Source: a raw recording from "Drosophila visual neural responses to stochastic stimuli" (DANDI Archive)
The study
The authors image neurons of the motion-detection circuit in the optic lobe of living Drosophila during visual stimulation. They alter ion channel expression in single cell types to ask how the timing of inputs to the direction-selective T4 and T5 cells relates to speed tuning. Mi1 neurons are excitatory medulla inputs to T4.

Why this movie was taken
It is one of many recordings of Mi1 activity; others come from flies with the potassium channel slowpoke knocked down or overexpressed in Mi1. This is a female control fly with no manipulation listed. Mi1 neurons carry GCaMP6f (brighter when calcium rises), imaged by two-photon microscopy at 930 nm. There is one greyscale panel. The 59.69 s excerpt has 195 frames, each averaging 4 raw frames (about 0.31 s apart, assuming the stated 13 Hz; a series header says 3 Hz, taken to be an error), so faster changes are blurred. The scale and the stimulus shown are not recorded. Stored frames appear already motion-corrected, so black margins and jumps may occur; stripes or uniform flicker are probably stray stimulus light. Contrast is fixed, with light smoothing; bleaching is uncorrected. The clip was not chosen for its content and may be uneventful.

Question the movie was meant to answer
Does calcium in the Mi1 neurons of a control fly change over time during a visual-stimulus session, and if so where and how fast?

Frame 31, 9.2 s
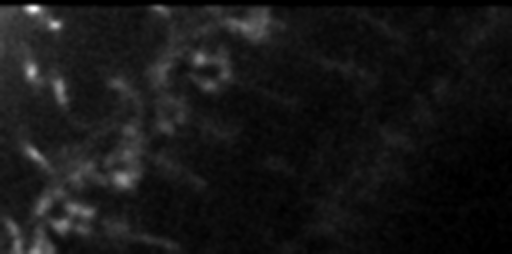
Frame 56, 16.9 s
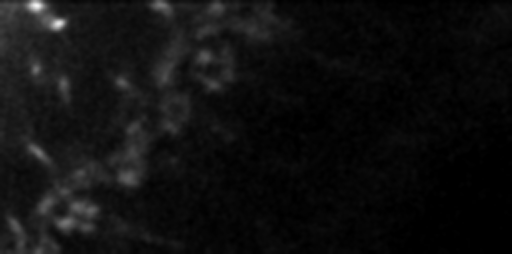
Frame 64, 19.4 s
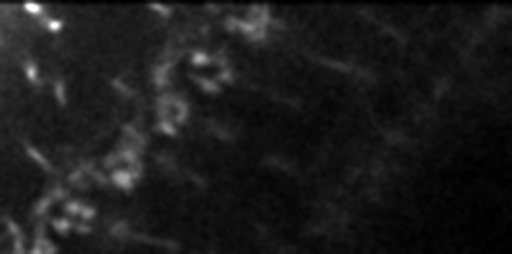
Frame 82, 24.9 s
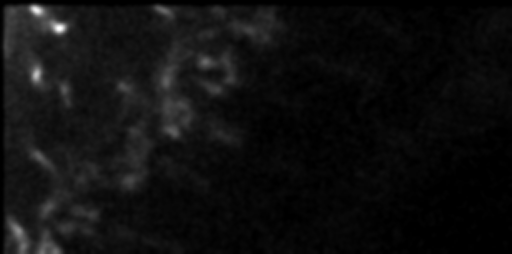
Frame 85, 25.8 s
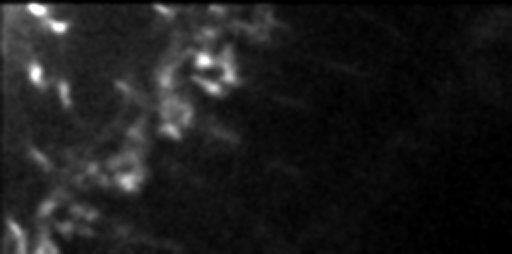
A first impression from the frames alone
A chain calcium rise may follow each recurrent far-side dimming. The far side fades from about 3.4, 13.5, 23.7, 33.5, 44.0 and 53 s. Each fade is followed by a chain peak, at about 4.9, 15.4, 25.8, 34.5-34.8, 45.2 and 54.2 s, roughly 1-2 s later. The chain brightens while the far side darkens, so a shared brightness gain cannot be the whole cause. Inference: one timed event, perhaps a stimulus transition or the fly's reaction to it, both drives Mi1 and changes the far side. Strong caution: the arbors rise about once every 3 s, several rises also fall near the far side's recoveries, and the match was found after the fact.

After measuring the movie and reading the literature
Ten-second fading does not clearly precede Mi1 peaks
One side of the picture darkened six times, once every ten seconds, each time with a small shift of the brain image, while the Mi1 brightenings that seemed to follow are so frequent that their timing is not convincingly better than chance.

The tests that would settle the cause could not be run: there is no calcium-insensitive channel, stimulus log or behaviour record, and only six cycles. What follows concerns one movie.

The far side of this Mi1 recording does fade, 6 times out of 6, at intervals of 9.85-10.15 s, to about half its brightness, in 30 of 30 far blocks each time. The brain image shifts the same way at all six. The bright/dim ratio climbs from about 1 at the left edge to about 2.5 on the right, and within far blocks neurites and gaps brighten together, with median slope 3.16; 19 of 30 blocks lie between 3 and 3.7, the rest between 1.6 and 5.2. Tilt, focus change or shading tissue would do this, though none was seen directly. Against it, the ratio is largest along a diagonal band that may be a deeper arbor layer, displacement explains 44% of the variance, and it does not predict brightness within the bright phase (r=0.03). Falling calcium in that layer therefore stays possible.

The chain's peaks are real, but there are 22 in a minute. The reader's six times give six hits, p=0.007, yet were picked with the peaks in view. Rule-set times give 4-6 hits, p=0.012-0.53 in the same kind of window, and latencies scatter from 0 to 2.5 s. The averaged chain after half-fade is 1.04 of its mean, p=0.37, and has no more ten-second structure than scrambled cycles, p=0.53. The arbors disagree: the lowest cluster rises after 5 of 6 fades, mid-chain after 3, and the ring falls after all 6. So there is no chain-wide rise, but a small one in the lower arbors is not excluded: injected rises of 0.2 were found only half the time, and the largest peaks do gather near one phase, a post-hoc count.

The same automatic test in the five other movies found no link: 1 of 3, 2 of 6, 2 of 5 and 5 of 6 fades, none above chance, and one movie without fades. The same fly's second clip fades strongly but irregularly.

The reader was right that a uniform gain cannot be the whole cause; the gain is not uniform, and the lowest arbors sit where it hardly changes. Movement-linked, spatially uneven fluorescence is known (PMC12214772), and air sacs can block two-photon light (PMC8846588). Frame averaging and clipping blur timing and darkest pixels but do not create the cycle. The source paper could not be opened. Conclusion: most likely a motion-linked imaging artefact beside frequent Mi1 activity; the proposed link is not supported.

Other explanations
Rival A: one event both moves the brain and drives Mi1. For: reader's times 6/6; half-fade rule p=0.012 in one of three windows; low cluster up in 5 of 6; background-divided ring2 p=0.031; the biggest peaks cluster at one phase (untested). Against: ring down in 6 of 6, mid up in only 3 of 6, chain shows no 10 s locking, scattered latencies, no replication in 5 movies. About 20%, mostly for a small rise in the lower arbors.
Rival B: the far fade is falling Mi1 calcium in a deeper layer. For: ratio greatest along a diagonal band resembling an arbor layer; displacement is an incomplete predictor; slopes vary. Against: gaps and neurites both dim in 30 of 30 blocks at 6 of 6 fades, shift in 6 of 6, and the top-right arbor dims in 6 of 6 as its position predicts. About 15%; a red channel would decide.
Rival C: stray stimulus light added on the right. An added light would give slope near 1; 30 of 30 blocks exceed 1.5. About 3%.
Rival D: bleaching, saturation or splicing. Six reversible cycles argue against it. Under 2%.
Rival E: behaviour-dependent neural gain. No behaviour record; chain mean is 0.96 dim against 1.04 bright and reverses after gain correction. Cannot tell.

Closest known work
Nearest: PMC12214772 (opened at passages). Two-photon imaging in moving Drosophila larvae; motion, deformation and intervening or occluding tissue cause spatially inhomogeneous intensity changes even from calcium-insensitive proteins, corrected by a smooth multiplier from a red channel. Same: smooth spatial gain linked to motion. Different: larva, free movement. Left as new: only that one Mi1 recording shows it every 10 s; this is an instance, not a finding.
PMC8846588 (opened at passages): air sacs and tissue under the adult head cuticle block 2-photon light. Different: static blockage.
PMC10103069 (opened at passages): visual motion drives retinal movement in head-fixed flies. Different: pseudopupil tracking, no fluorescence fade in the passages read.
PMC9651947 (opened at passages): a red channel excludes motion artefacts; shared and walking-related gain in visual projection neurons. Different cells. Cites Strother 2018 on the ON pathway, not opened.
PMC6079023 (abstract only): Mi1 imaging with inverse indicators; unrelated to fades.

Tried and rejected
First registration failed on a library argument, replaced by normalised cross-correlation. Tried: all circular shifts, 10 s folding, three peak windows with five rule-set fade definitions plus the reader's, gain correction, background division, Rayleigh test, injected bumps. Gain correction left rule-set p at 0.012-0.73 and the reader's times at 0.015, 0.158 and 0.015. With so many tests, single p values of 0.01-0.03 carry little weight. No shadow sweep resolvable at 0.31 s. My earlier statement that nearly all far-block slopes lie in 3-3.7 was too strong: 19 of 30 do. Processing: averaging 4 raw frames blurs latencies by 0.31 s and could hide a fast locked response; smoothing does not make a 10 s cycle; the stored motion correction leaves black margins and residual shifts but cannot halve far-side intensity in whole blocks; the fixed floor at 185.7 clips some dim pixels (median 3.5% per far block) and can exaggerate slopes in the darkest ones; the one-minute excerpt limits the test to six cycles.

